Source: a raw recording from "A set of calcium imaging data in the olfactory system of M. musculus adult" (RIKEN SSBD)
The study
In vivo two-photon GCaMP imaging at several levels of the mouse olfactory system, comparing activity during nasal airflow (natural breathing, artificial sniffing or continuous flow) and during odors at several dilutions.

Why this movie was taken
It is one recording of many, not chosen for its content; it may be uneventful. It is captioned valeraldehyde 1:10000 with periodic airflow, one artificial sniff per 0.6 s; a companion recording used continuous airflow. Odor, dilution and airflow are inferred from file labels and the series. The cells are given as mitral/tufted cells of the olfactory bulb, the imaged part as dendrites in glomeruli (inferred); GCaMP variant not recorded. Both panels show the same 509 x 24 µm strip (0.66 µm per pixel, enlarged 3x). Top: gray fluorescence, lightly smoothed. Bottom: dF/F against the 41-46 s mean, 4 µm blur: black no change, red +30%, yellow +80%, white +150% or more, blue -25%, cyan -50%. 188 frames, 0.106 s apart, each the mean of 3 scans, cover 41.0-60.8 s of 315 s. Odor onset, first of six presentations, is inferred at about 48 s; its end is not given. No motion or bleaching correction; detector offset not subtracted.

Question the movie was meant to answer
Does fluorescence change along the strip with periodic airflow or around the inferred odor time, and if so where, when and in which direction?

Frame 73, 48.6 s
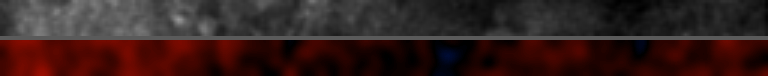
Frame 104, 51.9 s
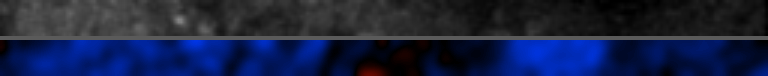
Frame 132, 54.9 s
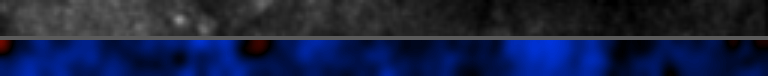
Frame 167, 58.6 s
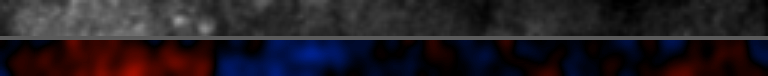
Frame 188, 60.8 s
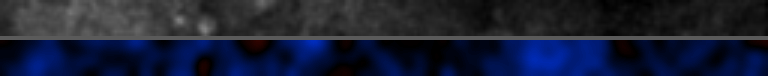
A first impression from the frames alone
About 10 s of selectively enlarged sniff responses that grow before fading. Seen: after the main response the sniff peaks at the brighter end grow to about 60% at 53.4 s, then decline to about 33%; the dimmest end follows and its kymograph shows persistently enlarged pulses to the end. The dimmer-side unit keeps its ordinary swing. Notes report that the continuous-flow companion lacks this phase. Inference: simple washout should only decline, so recovery from adaptation or inhibition, or short-term potentiation of sniff-driven input, may be involved. The odor offset is not recorded, so continued odor delivery also remains possible.

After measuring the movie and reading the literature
Brief odor leaves some sniff responses doubled for seconds
In one recording, after a brief smell, two parts of a mouse's olfactory bulb responded up to about twice as strongly to each later puff of air, rising for about 3 seconds and then fading slowly, while neighbouring parts did not change; leftover odor is the likeliest cause but was not measured.

The tests that would settle the cause could not be run: odor at the nose was not recorded, and only one of six presentations and no second periodic movie is available. What follows is one event in one strip.

Each artificial sniff raises calcium even before odor. At about 48.9 s the odor evokes a large response of two to three sniffs. Afterwards the brighter end and the dimmest end keep responding to every puff, more strongly than before: 17 of 17 later sniffs exceed the highest pre-odor peak in both. Brighter-end peaks climb from 0.35 at 51.0 s to 0.61 at 53.4 s, then fall to 0.33; the dimmest end goes 0.25, 0.34, 0.18. Fitted sniff amplitude reaches 1.96 and 1.97 times its pre-odor value and is still 1.43 and 1.49 times at the end, so the phase outlasts the file; the dimmer-side unit stays at 0.94-1.02. The gray panel agrees and motion is negligible. Averaging and blur affect the flat unit equally; excerpting hides the end but cannot make the effect.

Seventeen of 30 odor-responsive blocks show it, in two zones. The middle stretch responds to odor almost as strongly but does not, so this is not a general aftermath of activation. Affected blocks respond earlier to odor, clearly in continuous flow and less cleanly in the periodic movie, and gain follows odor response. A small remaining amount of odor, seen only by the more sensitive zones, would give this. The brighter end also dips after odor in the continuous companion; subtracting that trace shrinks the early growth but does not remove it. The first reader's statement that washout should only decline is therefore too strict, yet the dip is not the whole answer.

I favour residual odor sampled by puffs plus recovery from brief suppression (about 65%, inferred). Against it: almost no tonic signal under steady flow, growth at the dimmest end without a dip, an early-responding unit without after-phase, and a phase advance significant in only one zone. For a true gain change: both zones follow nearly one ratio curve despite twofold different baselines; against it, gain is uneven within zones. Trace odor already in the line could also give proportionality. Hence 'cannot tell'.

The nearest paper opened, PMC13066794, shows odor-specific activity in mitral/tufted glomerular dendrites long after odor; PMC8059884 shows facilitating and slowly declining input. This is a new case of a known kind. The likely source paper and two close papers could not be read.

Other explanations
1. Short-term gain increase of puff-driven (mechanosensory) input, about 17%. For: A and E share nearly the same ratio at all five windows although baselines differ about twofold; no tonic excess in A without pulses. Against: gain is not uniform inside the zones (1.41-2.13) and tracks odor response; mid, equally odor-driven, shows no gain, though its puff response is too small for a strong test.

2. Central change only (release from inhibition, persistent mitral/tufted activity), about 10%. For: post-odor states in bulb output are published. Against: zone-selective and puff-paced; no comparable tonic change in the companion.

3. Nasal metabolite (aldehyde to valeric acid) as lingering ligand, about 5%. For: published conversion with delay. Against: published metabolite responses are later and weakly modulated by inhalation; these are strongly modulated and not later.

4. Odor continuing at full strength to 60 s: rejected, because mid falls to baseline by about 51 s. Weak continued delivery is not excluded and behaves like residue.

5. Motion, bleaching, sampling or display artefact, under 3%: D flat, shifts negligible, gray panel agrees.

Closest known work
Nearest opened: PMC13066794 (passages): mitral/tufted dendrites in glomeruli keep odor-specific activity after odor for tens of seconds. Same structure and persistence; differs in that OFF patterns are inverted relative to ON, odor lasted 5 s, mice were awake, and the passages read show no puff-by-puff gain. What is left as new: a zone-selective enlargement of artificial-sniff responses after a brief odor, rising before it fades.

PMC8059884 (opened): glutamate input to mitral/tufted dendrites can facilitate over inhalations or decline slowly after offset, by odor and glomerulus; no enlarged odorless sniff response in the passages read.

PMC13684750 (opened): nasal conversion of aldehydes and esters to acids that accumulate with delay; weak sniff modulation, sub-second timing.

PMC7378796 (opened): sniff-locking without odor; no after-odor gain in the passages read.

PMC6397952 (opened): responses to concentration decrements on single sniffs; no after-phase in the passages read.

PMC3578271 (opened): transient OFF responses of juxtaglomerular neurons.

PMC4585128 (not opened, abstract): reduced responses after 30 s of odor, opposite sign.

Patterson 2013 (odor afterimage; PMC3761593 not open) and Matsumoto 2009 (persistent discharge): seen only as titles; both look close and may already cover this.

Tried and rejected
Image motion; saturation or repeated frames; colour-scale error; sniff-rate change; sampling beat (harmonic fits agree with raw peaks, D flat); bleaching (D unchanged). Purely monotone decay of peaks. Growth as entirely a masked dip (A still grows after subtraction). A phase shift shared by all zones (only E significant). A uniform gain factor inside the zones. Generic after-effect of strong response (mid excludes it). This exact trace in print: not found in 10 searches.

